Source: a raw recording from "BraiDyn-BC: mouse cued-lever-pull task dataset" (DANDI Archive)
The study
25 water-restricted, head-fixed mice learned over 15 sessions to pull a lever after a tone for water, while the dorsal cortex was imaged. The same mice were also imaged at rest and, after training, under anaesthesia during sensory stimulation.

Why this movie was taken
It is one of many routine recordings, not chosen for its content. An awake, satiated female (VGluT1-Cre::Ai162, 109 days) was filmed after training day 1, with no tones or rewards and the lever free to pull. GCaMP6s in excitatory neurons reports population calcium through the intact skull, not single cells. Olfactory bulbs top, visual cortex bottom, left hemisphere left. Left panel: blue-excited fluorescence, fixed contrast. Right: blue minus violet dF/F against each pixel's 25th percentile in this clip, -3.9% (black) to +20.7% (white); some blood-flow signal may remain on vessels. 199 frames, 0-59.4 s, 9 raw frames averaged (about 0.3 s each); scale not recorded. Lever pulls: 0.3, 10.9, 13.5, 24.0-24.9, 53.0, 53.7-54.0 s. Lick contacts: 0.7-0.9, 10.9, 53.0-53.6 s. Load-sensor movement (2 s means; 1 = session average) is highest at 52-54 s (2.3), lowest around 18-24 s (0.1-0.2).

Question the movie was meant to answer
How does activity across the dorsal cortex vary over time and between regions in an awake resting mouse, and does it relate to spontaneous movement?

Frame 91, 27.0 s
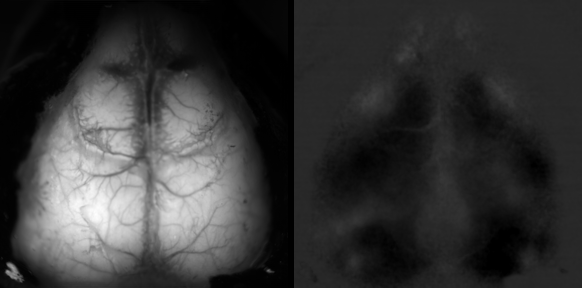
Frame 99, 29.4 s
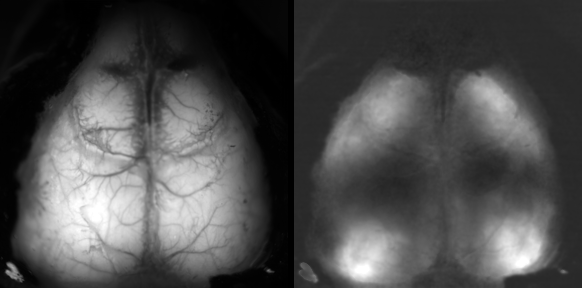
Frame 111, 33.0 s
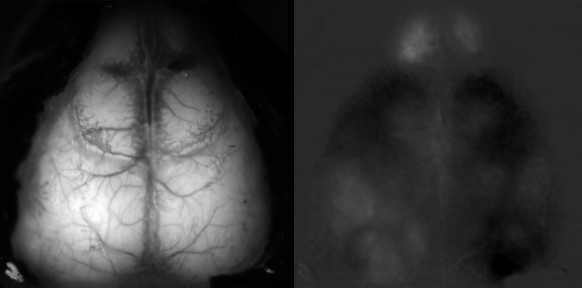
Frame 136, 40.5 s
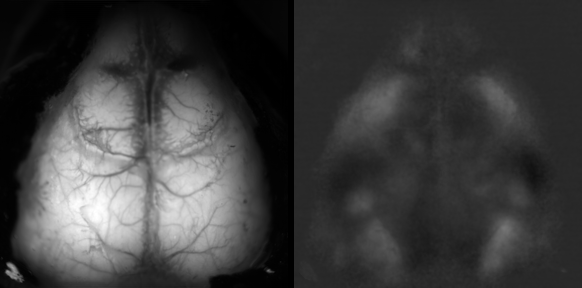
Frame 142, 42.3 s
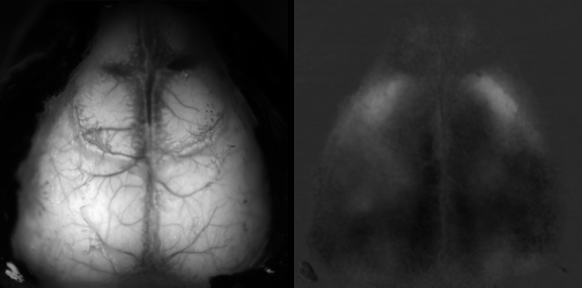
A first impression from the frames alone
Deep visual troughs follow visual surges after about 1-2 s, so some frontal-visual 'opposition' may be a rebound or a blood-volume echo. Seen: frames and notes give surge-trough pairs in the same patches: 22.5 then 23.7 s, 33.6 then 35.4 s, 42.6 then 44.1 s, 46.5 then 48.6 s, and 56.4 then 57.6 s. The troughs at 23.7, 35.4 and 57.6 s are sharply limited to posterior patches on both sides. Known: increased blood volume lags neural activity by roughly this time and absorbs light; neural suppression after a burst could look similar. Inference: the visual trough beside frontal activity at 23.7, 44.1 and 57.6 s may be set by the previous visual surge rather than by frontal suppression of visual cortex. The notes mention delayed blood volume trough by trough but do not test this rule across events.

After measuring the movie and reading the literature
Visual lows after surges: chance, partly blood
In one minute from a resting mouse, deep visual-cortex lows followed bursts of activity no more often than expected (6 of 18 bursts) once a delayed blood signal was subtracted, and at 2 of the 5 listed lows that blood signal was not dark at all, although other mice do show some excess.

Tests that could not be run come first: no electrophysiology, no calcium-insensitive fluorophore, no raw violet frames and no whole session. Cause is therefore inferred. One test went against a simple negative: pooled over six movies, 37 of 82 surges are followed by a deep visual low, against 0.32 expected.

The reader saw deep lows in visual cortex one to two seconds after bright surges and suspected rebound or blood volume. The left panel is blue fluorescence and the right is blue minus violet, so the blood-sensitive violet trace can be recovered; it is slow and reproducible.

Four of the five listed lows are there at the listed times. One follows a weak surge, one follows an intervening surge, one deepens only at 2.4 s, and the 48.6 s low is lost on correction.

As a rule in this clip, the idea fails after correction. Six of 18 surges are followed by a deep low, surrogates give 0.40, and 7 of 18 are preceded by one. Surge size does not predict depth. One right-hemisphere ROI dissents with 10 of 19.

The blood echo itself is real. Violet is lowest 0.9-1.2 s after visual activity in six of six movies, and uncorrected blue lows lean on it. Violet is dark at three of five lows, so blood may dominate at 44.1 and 48.6-48.9 s. At 35.4 and 57.6 s it is not dark in any of four ROIs, and no violet scaling from 0 to 2 removes those lows.

The frontal-visual opposition is weak here: correlation is +0.40, and frontal activity is clearly high at one of five lows, 23.7 s. Movement is unremarkable at the lows at 2 s resolution.

Elsewhere the case is open. Mouse 51 (11/16) drives the pooled excess; mouse 119 shows none (1/7). Scaling violet x2 reduces the total to 25 of 80, so incomplete correction and true rebound both remain possible.

Display and processing matter. Zero is each pixel's 25th percentile, so black lows are expected in any fluctuating signal. Clipping at -3.9% hides depth: the right visual core is fully black at 23.7 and 36.0 s, which biases recovered violet downward and so works against my reading. Averaging over 0.3 s cannot create pairs 1-2 s apart (inference), but unit violet subtraction may leave or add blood signal, and 60 s is a short excerpt in which five pairs can be picked by eye.

The nearest opened paper (PMC10592480) already reports delayed haemoglobin after resting neural events and frontal fluctuations that decouple anterior from posterior cortex.

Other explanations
1. Blood-volume echo in the lows. Contributes to uncorrected blue at 3 of 5 lows; for 44.1 and 48.6-48.9 s it could be the main cause if violet should be scaled x1.5-2. As the cause of all five, about 5%: not dark at 2 of 5. As a residual in the corrected signal generally, about 25%, because the pooled excess vanishes near x2. 48.6 s is a case that correction already removes.

2. Neural rebound after surges. About 15% as a contributor in this mouse's clip (6/18, not above surrogate). More open elsewhere: mouse 125's post-surge minimum is 1.3% below its pre-surge minimum (p 0.03, uncorrected for six movies). Mouse 51 has 11/16 followed vs 5/16 preceded, although its mean minima are time-symmetric (+0.48, p 0.82). Mouse 119 goes the other way (1/7 followed, 5/7 preceded).

3. Frontal suppression of visual cortex. About 5% as the general cause here: r +0.40, lows in 10% of frontal-high frames vs 26% of frontal-low frames, and frontal at its 79th, 28th, 58th, 26th and 53rd percentile at the five lows. Not excluded for 23.7 s alone.

4. Movement. Load sensor at the five lows 0.2, 1.0, 0.7, 0.7, 0.6 vs median 0.7; r 0.06 with visual activity in 2 s bins. Too coarse to exclude brief movements.

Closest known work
Nearest: PMC10592480 (opened, passages). Neural events in awake resting mice are followed by haemoglobin increases (1.5 s lag used), and anterior lateral frontal fluctuations reduce anterior-posterior correlation. Same delayed blood response and a ready reason for frontal and visual areas to part; in the passages read it does not test whether visual lows follow visual surges.

PMC5003860 (opened, passages): haemodynamic absorption gives negative contrast in raw GCaMP images, removed by correction; stimulus-evoked, reflectance-based.

PMC12119086 (opened, passages): haemodynamic occlusion measured with GFP, spatially heterogeneous; a caution on any correction.

PMC6284571 (opened, passages): simultaneous calcium and haemodynamic imaging at rest; no undershoot test in the passages read.

PMC8608657 (opened, passages): PCA-ICA removal of blood signals.

What is left as new: only the event-by-event test of low after surge, which is negative in this clip and unsettled in the pooled movies. Seven searches found no paper making it.

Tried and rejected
- First two scripts failed on array shape.
- My first version claimed that lows after surges are simply at chance and that blood is not involved. Pooled counts, settings and ROI checks forced it to be narrowed to this clip's corrected signal.
- Autocorrelation: only weakly negative after 1.5 s, about -0.14.
- Frontal activity added to an autoregressive model: no gain (R2 0.366 to 0.363).
- Regression slope of blue on violet: unstable (0.63 to -0.83), because violet lags calcium; a sweep was used.
- Mean level after minus before surges: no clear drop in any movie, SE about 1-2%.
- Past activity predicts corrected signal in mouse 119 only (R2 0.22), where the post-surge level is higher, not lower.
- In the task movie, corrected lows follow larger maxima (p 0.02) with dark violet (p 0.03).

